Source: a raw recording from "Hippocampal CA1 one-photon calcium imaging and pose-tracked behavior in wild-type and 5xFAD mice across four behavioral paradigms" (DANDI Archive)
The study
A collection of 201 sessions from 47 wild-type and 5xFAD mice, in open fields and a contextual fear task, some given saline or the NMDA-receptor blocker MK-801, made for asking how CA1 cells represent place, movement, objects and context.

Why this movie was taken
It is one fear memory test. A wild-type male, 12 months old, is back in the chamber it explored two weeks earlier and where, 7 days earlier, it got a footshock followed by MK-801 (0.3 mg/kg). No shock or injection today. Dorsal CA1 is filmed through a GRIN lens in the freely moving mouse; GCaMP6s brightens as calcium rises in active neurons. Left: fluorescence. Right: local dF/F above each pixel's 30th percentile, diffuse background removed, black 0 to white +23.1%; field-wide changes show only on the left. Pixels 2.5 µm; 178 frames, about 0.34 s apart, each averaging 10 raw frames, so faster events blur. Rigid motion corrected; bleaching not. The clip starts 37 s into the session. Scored freezing: 0.0-0.4, 1.8-3.6, 5.3-7.8, 8.4-10.6, 13.2-14.4, 46.2-48.2, 56.4-57.5, 58.5-59.4 s; the body motion index is highest about 18-34 s. The lab log marks the session non-standard (imaging ended early, after this clip).

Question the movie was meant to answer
Which CA1 cells are active during re-exposure, when and where, and does activity vary with movement or freezing?

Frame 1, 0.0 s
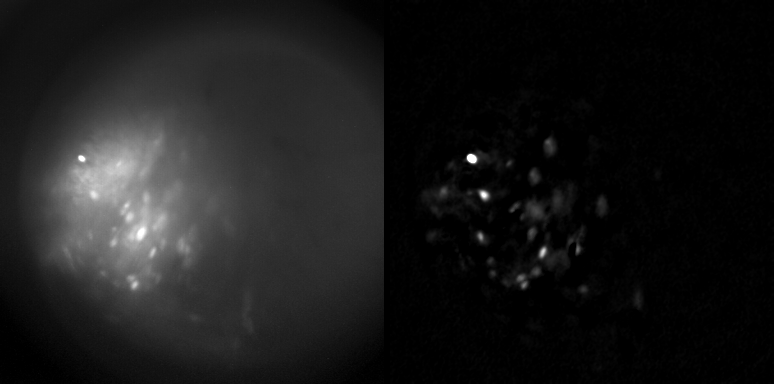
The movie follows pyramidal neurons in dorsal CA1, which turn CA3 and entorhinal input into sparse, place- and context-dependent firing, with local interneurons keeping most cells quiet at any moment. When a cell fires a burst, calcium enters through voltage-gated channels and GCaMP6s brightens; the sensor decays over a second or more, so each glow reports recent spiking. The test asks which cells fire as the mouse re-enters the shock chamber. MK-801 given after the shock may have weakened consolidation of the memory, but one mouse cannot show that.

At this moment, within a brief scored freezing bout, a small subset of cells is active. One compact cell at the edge of the labelled population is well above its own baseline, saturating the dF/F scale; a neighbour and a few scattered somata are moderately raised, with a weaker cluster at the opposite edge. The cell with the brightest large soma in raw fluorescence shows only a modest rise, so its brightness is mostly resting signal, probably from high expression. Broader, soft patches are probably out-of-focus cells or neuropil. Much of the lens field shows no resolvable cells, so silence there says nothing about firing. One frame cannot yet tie any cell to freezing.

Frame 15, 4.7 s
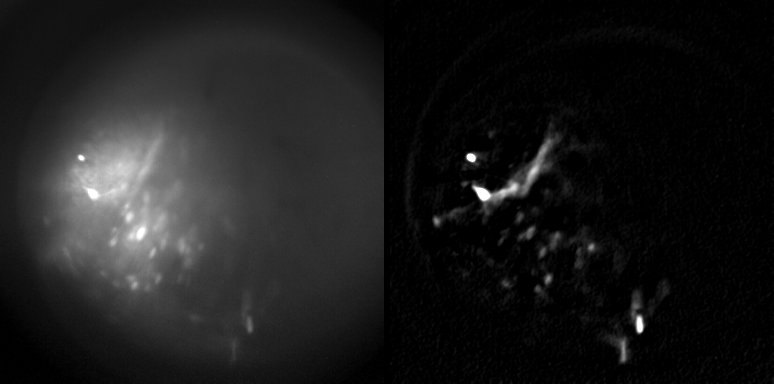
Activity passes between separate CA1 neurons rather than rising together. The neighbour cell and scattered somata active at the start fade. From 1.3 s, half a second before freezing is scored, a cell at the outer edge of the population lights up along a branching process; it brightens again at 2.7 s, probably a second burst, and stays visible through 4.0 s. By 3.0 s, within that bout, a cell at the population's opposite edge fills several branches, peaking at 3.4 s. Two of the branches lose calcium faster than the soma, which is still bright at 4.0 s. From 4.4 s, between freezing bouts, the neighbour cell reactivates far more strongly, filling a long process with calcium, while a second structure appears near the opposite-edge cell.

Calcium this far out probably reflects strong bursts with back-propagating spikes opening dendritic channels. The processes could belong to obliquely viewed pyramidal cells or to oriens interneurons. A faint rim in dF/F suggests residual movement, so weaker somatic changes are uncertain.

The compact cell is bright enough to saturate the display, so its steady glow cannot yet separate continuous firing from calcium left by one large earlier load. No freezing preference can be claimed yet.

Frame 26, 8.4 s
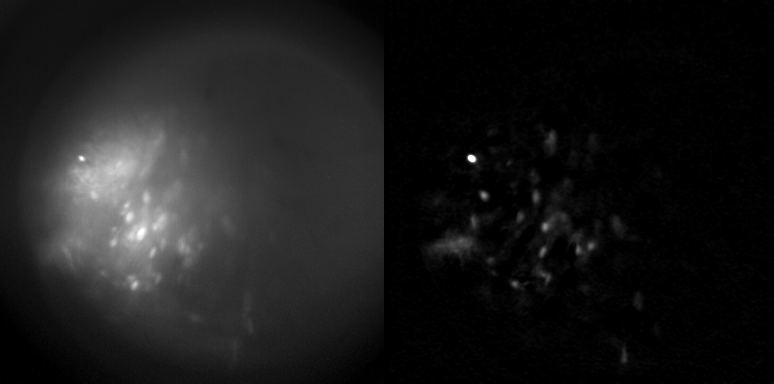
The strong bursts end and CA1 returns to weak, scattered activity. The neighbour cell gets no visible second burst: calcium fades along its long process by 6.0 s, while the soma stays bright past 7 s and is only modest at 8.4 s. Thin processes probably clear calcium faster because they have more membrane per volume, though their smaller signal would also vanish sooner. The opposite-edge cells fade too, mostly by 6.7 s.

These cells peaked before the 5.3-7.8 s freezing bout, so their glow during it is probably leftover calcium and slow sensor decay, not freezing-related firing.

Late in that bout, from 6.7 to 7.7 s, several small somata in the main cluster and softer, probably deeper cells rise modestly. At 8.1 s, just before the next bout, a diffuse patch appears at the outer edge and persists at 8.4 s, probably neuropil or out-of-focus cells. The compact cell still tops the dF/F scale, but in raw fluorescence it has dropped by about a quarter since 6 s with no fresh rise, so its calcium is falling rather than being held up by constant firing.

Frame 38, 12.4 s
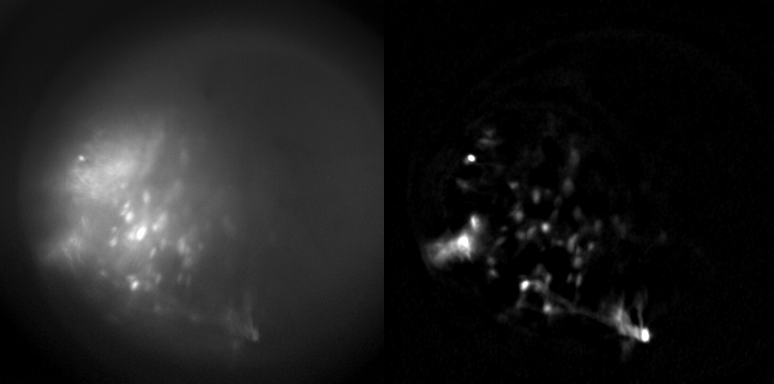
CA1 leaves its quiet spell through repeated, staggered bursts in a few branching cells, probably a mix of shared input and each cell's own burst firing. Activity is lowest at 9.1 s. At 9.7 s, still during freezing, the outer-edge patch flares with an adjacent soma, dips, then rebuilds. At the opposite edge a second cell, its soma about 40 µm from the one that burst at 3.4 s, fills a fan of branches at 10.4 s, fades by 11.8 s, and is brighter than before at 12.4 s. That rise needs new calcium entry, so it fired again.

Between those peaks, a soma in the lower cluster fills a branched process running roughly 300 µm toward this fan cell. It peaks while the fan cell is dim, so they are probably separate neurons with overlapping processes. Such long lateral processes could be oriens interneuron dendrites or pyramidal dendrites lying in the image plane.

The outer-edge patch now has a bright core, so it probably contains an active cell rather than only neuropil.

Both edge sites are active during freezing and after it ends at 10.6 s, arguing against freezing-only firing. Scattered somata rise at 12.4 s, but a faint lens rim suggests movement contributes.

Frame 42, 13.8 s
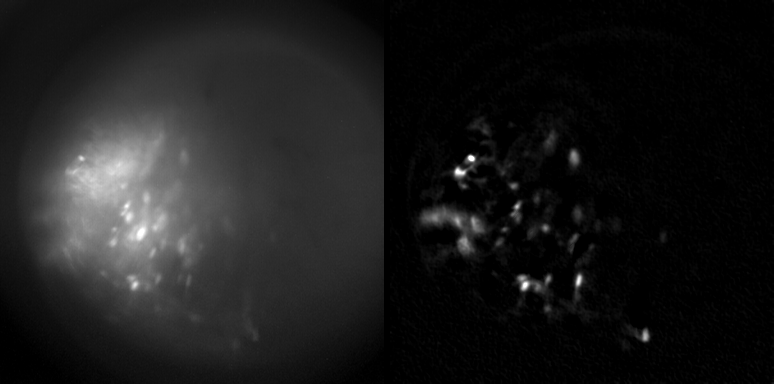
CA1 activity is handed on to new cells as the edge bursts die down. In the opposite-edge cell, calcium drains from the branches first and the soma stays brightest, repeating the earlier process-before-soma decay.

Near the compact cell, a soma fires by 12.8 s and briefly fills a thin process; by 13.8 s it has dimmed and a second branched structure lies bright between them. These are probably two cells with intermingled processes. At the outer edge, the first diffuse band fades while a parallel one rises from 13.4 s, so that patch probably holds at least two sources.

An elongated lower-cluster cell and its short process rise at 12.8 s and peak around 13.1-13.4 s, while an isolated oval soma climbs more slowly through 13.8 s, suggesting continued firing.

Freezing starts at 13.2 s, but these onsets fall on both sides of it. The ensemble therefore changes without one shared switch at freezing onset, though a single bout cannot exclude freezing-tuned cells.

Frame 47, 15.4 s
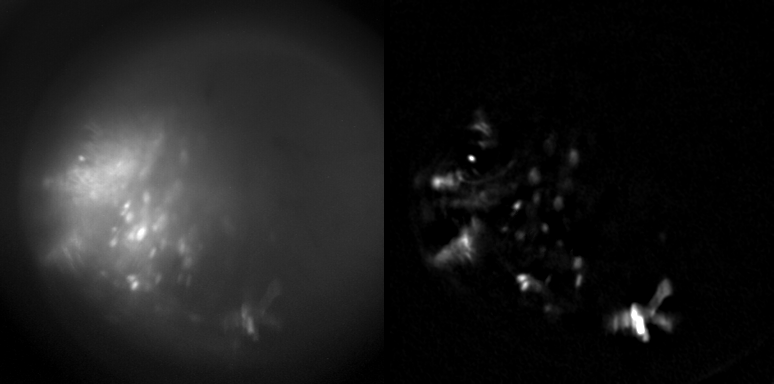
CA1's edge neurons fire a new round of strong bursts as freezing ends at 14.4 s. Next to the compact cell, the branched structure fades, and by 14.4 s a different neuron is filling at the outer edge. Its soma peaks at 14.8 s, while a curved process nearly 200 µm long stands out most at 15.1 s and weakens by 15.4 s. Below it, the earlier band dies away and a striated wedge rises from 15.1 s, supporting several overlapping sources there.

Most abruptly, the opposite-edge site goes from the fan cell's soma, which had partly refilled from 14.4 s, to a thick, multi-branched burst between 15.1 and 15.4 s. The rise is visible in raw fluorescence too, so calcium entered quickly through many processes. Its soma and branch pattern match the burst at 3.4 s, so this is that first opposite-edge cell firing again while its fan-shaped neighbour wanes.

In other work, about half of CA1 somatostatin interneurons rise with running speed [PMC10808551]. Movement does not explain this burst, though: the body motion index stays low from 14 to 18 s despite the end of scored freezing. Meanwhile, the isolated oval soma slowly dims and the cell above the elongated one rises.

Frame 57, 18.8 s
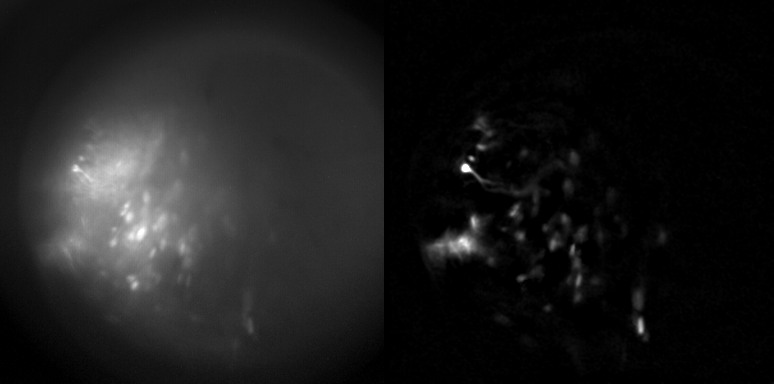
CA1 first lets the large edge burst run down, then recruits a broader set of cells as the mouse enters its most active period, about 18 s on. In the opposite-edge site, calcium leaves the branches by 17.8 s while a narrow soma stays bright; a faint process above it then strengthens by 18.8 s, probably a neighbouring cell.

The curved process below the compact cell refills at 16.5 s and fades by 17.8 s, so its neuron probably fired again. By 18.1 s a separate soma beside the compact cell floods a forked process roughly 300 µm long; at 18.8 s the soma is still strong while the far process fades, suggesting a strong burst with widespread calcium entry.

By 18.8 s the outer-edge patch flares again with the same wedge-and-soma shape as at 9.7-12.4 s, so the same source has probably fired anew, and many main-cluster somata rise. Shared locomotor input is plausible, but a faint lens rim means residual motion may add to the weaker rises. The compact cell drops well below the top of the dF/F scale. In raw fluorescence it has been declining steadily, with a time constant of about 11 s against roughly 1 s for the opposite-edge soma, which looks like slow calcium clearance or winding-down activity rather than a sudden stop.

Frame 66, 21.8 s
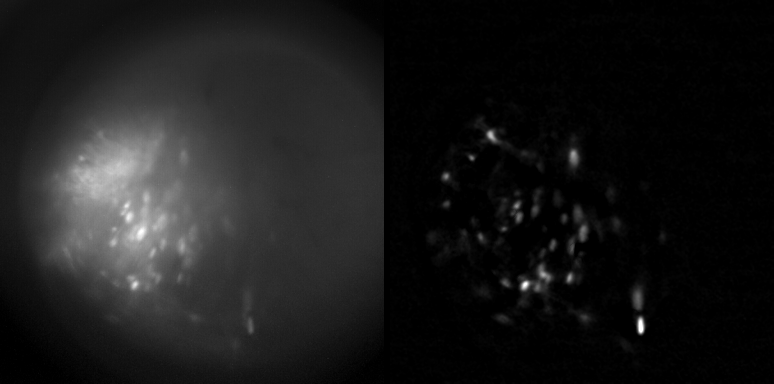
CA1's edge neurons burst one after another while many pyramidal-layer somata stay moderately active, now in the clip's most mobile stretch with no scored freezing. From 19.1 s the opposite-edge cell that burst at 3.4 and 15.4 s fires again with the same soma and branches. The branches clear by about 20.8 s, and the soma then declines smoothly, so its longer glow may be leftover calcium and sensor decay rather than continued spiking.

The lower-cluster cell and its long process light up with that burst, showing that these two separately active sources can also coincide, perhaps through shared input. Its process fades, but its soma persists and neighbouring somata join by 21.5 s.

Along the outer edge, the diffuse flare wanes as a soma with an inward process rises at 19.8 s, a parallel one peaks near 20.8 s, and a third, farther along, is bright by 21.5 s. This order could reflect changing position or behaviour, or chance.

The scattered somata remain raised after the lens rim largely disappears, supporting real calcium signals. The compact cell stays dim after its bright neighbour fades, so its decline is not an effect of that neighbour.

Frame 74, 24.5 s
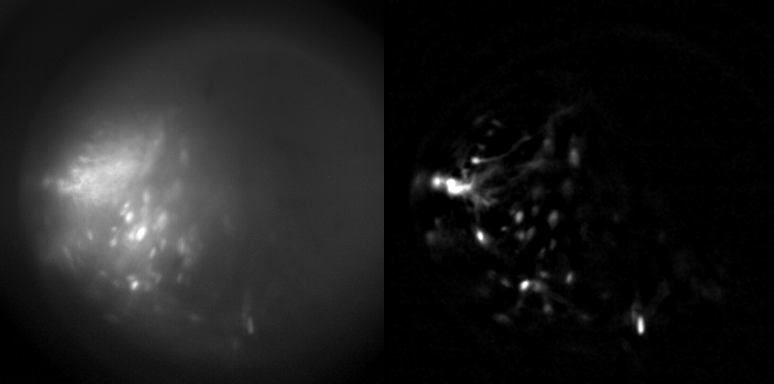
CA1's outer-edge neurons fire a sequence of bursts, ending in one of the largest so far. By 22.8 s a compact soma saturates, with a diffuse, finely striated band reaching about 150 µm outward, probably its dendrites and out-of-focus branches. The band fades over the next 2 s while the soma stays bright, the same process-before-soma decay.

A different cell fills one thin, gently curved process, roughly 300 µm long, by 24.2 s. One frame later two adjacent bright bodies flare, at the site that burst at 14.8 s, and branches fan across the labelled population. The rise shows in raw fluorescence, so it is real calcium entry, probably a strong burst with back-propagating spikes or a dendritic plateau. Many somata along this edge send processes inward, and the fan looks like a pyramidal dendritic tree seen side-on, though an interneuron is not excluded.

The lower-cluster cell refills its branches, and the opposite-edge soma, dim by 23.5 s, fires again. All this falls within sustained mobility, so movement level alone does not explain which cells fire when; changing position could.

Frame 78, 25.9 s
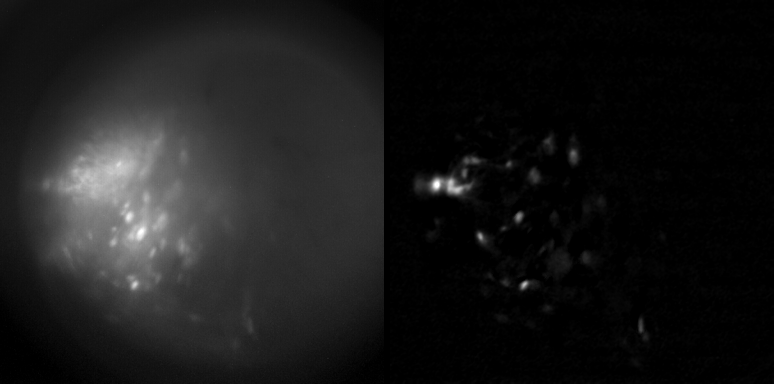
CA1's largest outer-edge burst runs down while a few other cells switch on, so active membership turns over even though the mouse is still in its mobile period. Calcium leaves the many-branched fan by about 25.2 s, while the two bright bodies at its base remain strong, again fading from branches before soma. The curved process outlasts the fan and fades mainly after 25.2 s, supporting a separate neuron. At 25.5 s fine arched processes appear beside the bodies, a different pattern that probably marks another overlapping cell.

The opposite-edge soma declines steadily and the lower-cluster cell loses its branches, so both bursts have probably ended. Many main-cluster somata dim too, although a faint lens rim also disappears, so reduced motion may contribute. Against this decline, a soma near the fan's former path and a softer one to the side of the cluster rise by 25.5 s. A broad, rounded glow between cluster and softer soma builds more slowly from 24.8 s, probably a deeper, out-of-focus cell.

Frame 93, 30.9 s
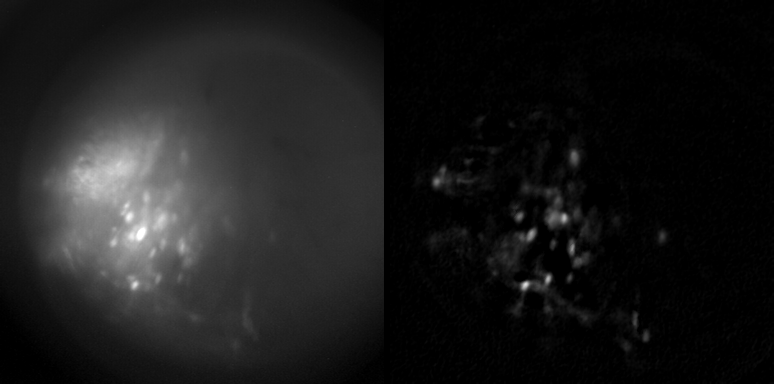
CA1 activity shifts from the outer-edge burst site to the main cluster, still within the mobile period. The two outer-edge bodies are dim at 26.9 s, though the streaky cluster texture then suggests motion or defocus adds to that dip. At 27.2 s they flare and fill branches on both sides, peaking at 27.5 s. The branches nearly clear by 28.2 s while the bodies stay bright, then refill in the same pattern at 28.5 s. That needs new calcium entry, so the site fired a second burst about 1 s after the first. At 29.5 s a thin winding process fills from beside the bodies, a different pattern that may belong to another cell. By 30.9 s only a weak soma remains.

As this site falls, many cluster somata rise together by 30.2 s and mostly persist, during the highest body motion of the clip. The lower-cluster cell, dim since 26.9 s, refills its branches and long process, and an isolated soma appears in the formerly silent lens field. Changed position or shared input could recruit this new set, but a faint lens rim at 30.9 s and dark gaps beside bright somata mean displacement may exaggerate the weaker rises.

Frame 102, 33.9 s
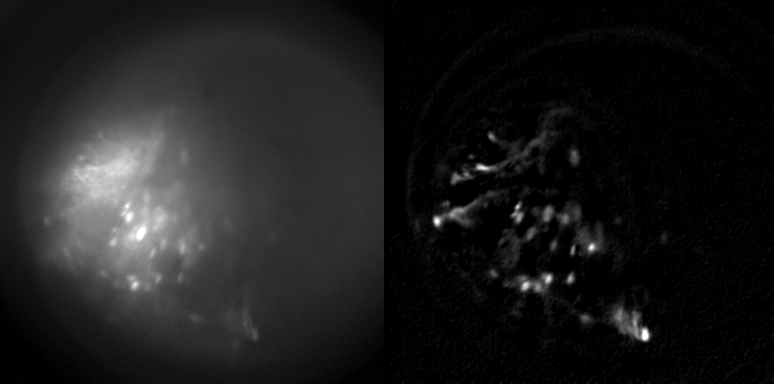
CA1's edge neurons fire in two rounds as the most mobile period closes, while the main cluster changes more gradually. At the opposite edge the fan-shaped cell fills its branches from 31.2 s, loses calcium from them first while its soma stays bright, then refills them between 33.6 and 33.9 s, so it fired a second burst. The lower-cluster cell was already filled when the first round began; its long process keeps fading through the second while its soma brightens modestly, again pointing to separate neurons that sometimes overlap in time.

At the outer edge, a thin curved process stands out at 31.2 s and fades by 32.9 s. Another soma fills a single thin process at 33.2 s, visible for little more than one frame. By 33.6 s a soma floods a tapering, branched process matching the outer-edge cell last seen this bright at 1.3-4.0 s, so one neuron fired both during early freezing and now, without freezing. A second branched arbor above it strengthens by 33.9 s. The last two show in raw fluorescence, so calcium entry is real, although the lens rim warns that motion may sharpen some edges.

In the cluster, one lateral soma appears at 32.9 s and brightens sharply by 33.6 s, while the isolated soma fades. Position or shared input could drive this turnover; mobility alone does not explain it.

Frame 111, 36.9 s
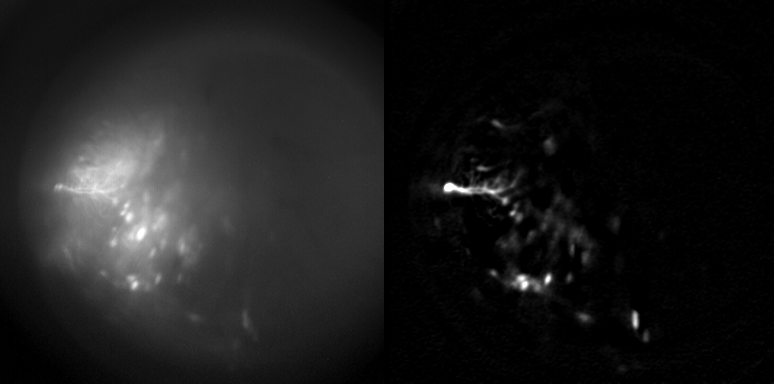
CA1's outer-edge neurons keep firing large bursts as the most mobile period ends, with no freezing scored, so neither high mobility nor freezing is required. By 34.2 s the upper arbor floods its soma and a curved process roughly 300 µm long. Calcium then retreats from the far end toward the soma, leaving only a short stump by 36.3 s.

By 36.9 s that soma is dim and a different cell nearby saturates, filling a thick trunk that splits into fine branches. Raw fluorescence resolves them too. This trunk-and-tuft form suggests a pyramidal dendritic tree, though an interneuron is not excluded. The new burst may lower its neighbour's computed dF/F.

At the opposite edge, the branches clear by 34.9 s and leave two somata. The once-saturated one weakens while the elongated one stays bright, now clearly supporting two cells. Several lower-cluster somata brighten by 35.6 s and partly persist, while lateral somata peak around 35.6-36.3 s and fade, so cluster membership keeps turning over.

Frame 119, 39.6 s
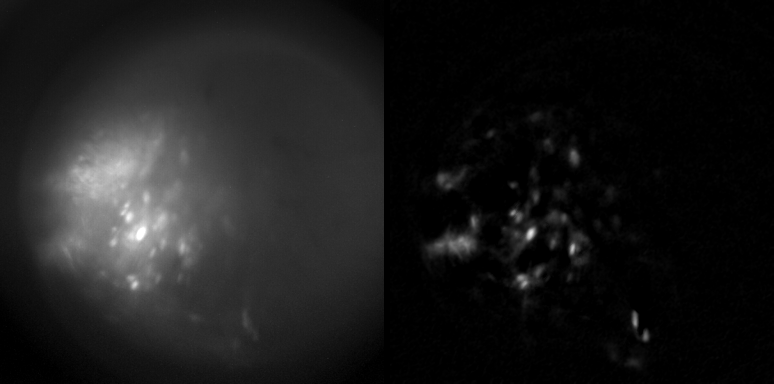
CA1 passes from large edge bursts to moderate activity in the cluster, with no freezing scored. In the trunk-and-tuft cell, calcium leaves the fine branches by 37.9 s, then the trunk, then the soma by about 39 s, the usual order. A diffuse patch around it strengthens from 38.6 s and then weakens, probably a second, out-of-focus source.

At the opposite edge, the smaller, recently weakened soma saturates at 37.9 s with a broad fan of branches that mostly clears by 38.6 s. The elongated neighbour was already active, and the fan matches the one at 31.2 and 33.9 s, so the same smaller cell fired this new burst.

In the cluster, the lower group declines slowly, while the large soma that is brightest in raw fluorescence climbs from about 38.3 s. It now adds activity to its high resting signal, although dark gaps nearby mean displacement may contribute. Higher up, an isolated soma also brightens. At 39.6 s a diffuse band flares farther along the outer edge, also in raw fluorescence. It has the wedge shape and companion soma of the flares at 9.7-12.4 and 18.8 s, so the same source is probably firing again.

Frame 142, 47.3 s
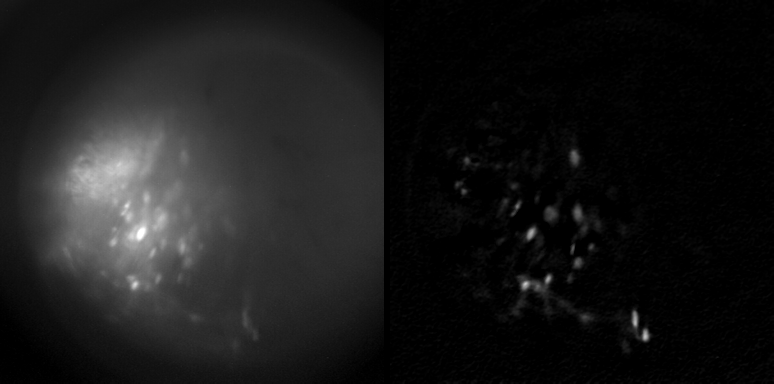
CA1 activity drops to a sparse set of cells, then spreads back through the main cluster around the next freezing bout. The outer-edge wedge strengthens to a peak at 40.3-40.6 s, gaining the bright core and neighbouring soma seen in its earlier flares. That makes one or two repeatedly bursting cells with defocused dendrites a likelier source than neuropil alone, though a weaker, broader glow at 44.7 s leaves room for both.

At the opposite edge, the fan cell bursts at 40.3 s together with this wedge and clears after 41.0 s. As both sites fade, most cluster somata are dim by 43.6 s. The elongated opposite-edge cell stays bright throughout. The fan cell then refills its branches at 45.0-45.7 s, peaking at 45.3 s, so it fired a further strong burst about a second before freezing is scored.

From about 44.7 s several cluster somata rise, and by 46.0 s, just before freezing is scored at 46.2 s, the lower-cluster cell has begun refilling its branches. Its soma and long process are stronger at 47.3 s, during freezing. This recruitment therefore began while the mouse was still moving, perhaps as it prepared to stop, but narrow bright slivers beside dark gaps suggest displacement exaggerates some rises.

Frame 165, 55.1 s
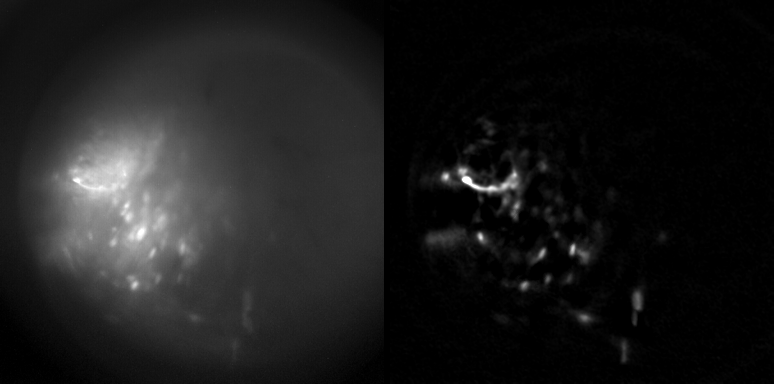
CA1 keeps handing activity between cells after freezing ends at 48.2 s, finishing in a strong outer-edge burst. At 49.0 s, within a second of the bout's end, the compact cell's neighbour fires again, filling the same long process as at 4.7 s and fading over the next second. The lower-cluster cell is still filled with calcium until about 50 s, then loses its branches by 51.0 s and its soma dims. The bright spot at the far end of its long process stays lit through 55.1 s, so it may be a separate soma.

At the outer edge, two parallel somata with thin inward processes are active at 49.4-50.0 s, at the places where similar cells fired near 20 s. From 51.0 s the banded cell that fired at 22.8 s reactivates; its soma saturates by 51.7-52.0 s with the same diffuse outward band, then declines slowly. By 55.1 s, another cell floods a thick curved process roughly 170 µm long, with finer branches at its inner end. Raw fluorescence confirms this calcium entry, which comes before the next scored freezing at 56.4 s.

At the opposite edge, the smaller soma fades as a broader body rises by 50.0 s and persists, probably a neighbouring cell with sustained firing.

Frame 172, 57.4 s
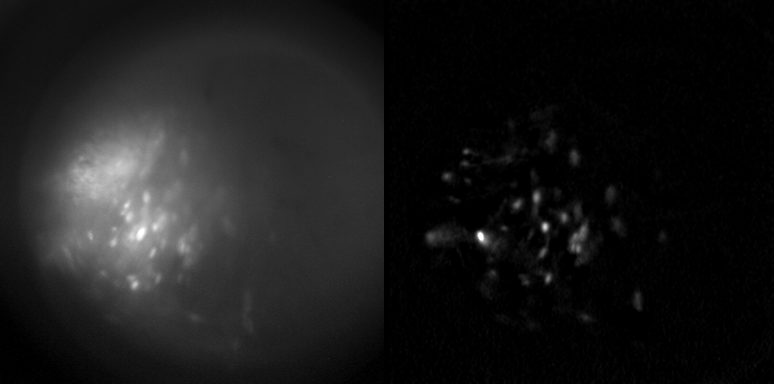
CA1 again passes activity from outer-edge bursts to many cluster somata around a freezing bout. In the curved-process cell, calcium leaves the inner branches first and then the main process, leaving a weak stub by 56.7 s, the usual retreat toward the soma. As it declines, a soma farther along the outer edge brightens to saturation by 55.4 s, and its diffuse outward band strengthens to 55.7 s. It is the banded cell of 22.8 and 52.0 s bursting again, and the soma outlasts the band. A fainter, thin process above the curved one shows by 56.4 s and clears within about a second, probably another neuron.

Cluster somata step up at 55.7 s, before freezing is scored at 56.4 s, and several persist through 57.4 s. This repeats the order near 46 s and could reflect slowing or location, but two bouts are few. The lens rim flashes at that same 55.7 s frame, so displacement probably exaggerates the first step; the rises that remain after the rim vanishes are better evidence of real calcium.

At the opposite edge, the broad body dims steadily, so its sustained firing has probably eased.

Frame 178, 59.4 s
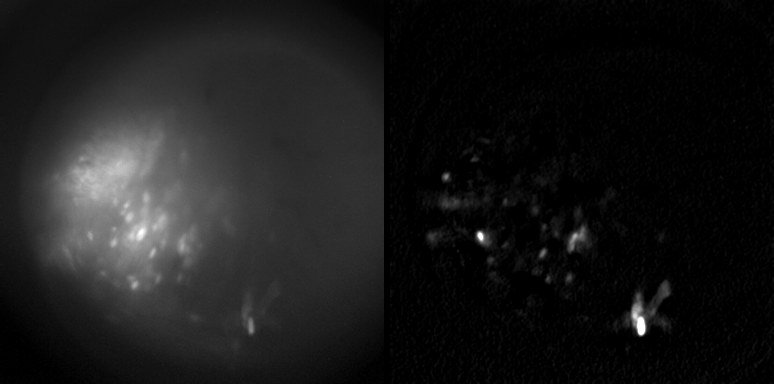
CA1's opposite-edge site fires one of the clip's strongest bursts as the last freezing bout begins. The broad body recovers slightly by 58.1 s, so its firing had not simply run down. At 58.4 s a faint structure appears below it, and by 58.8 s a soma there saturates and several thick branches fill, also in raw fluorescence. Soma and branches match the bursts of 3.4, 15.4 and 19.1 s, so this is the first opposite-edge cell, after a long gap in which its fan-shaped neighbour did the large bursts. Calcium leaves the side branches by 59.4 s, while the soma and one oblique process outlast them. The onset straddles scored freezing at 58.5 s. Since this cell also burst during freezing at 3.0 s and during mobility at 19.1 s, it is not freezing-specific.

Main-cluster somata dim through this bout, unlike the rises near 46 and 56 s, which weakens any link between cluster recruitment and freezing. A small lateral group declines more slowly.

At the outer edge, a soma with an inward process brightens by 57.8 s and loses the process first. The banded cell's band brightens again at 58.1-58.4 s, a smaller burst, before fading under a still-saturated soma; another diffuse band rises at 59.4 s, probably a separate source.

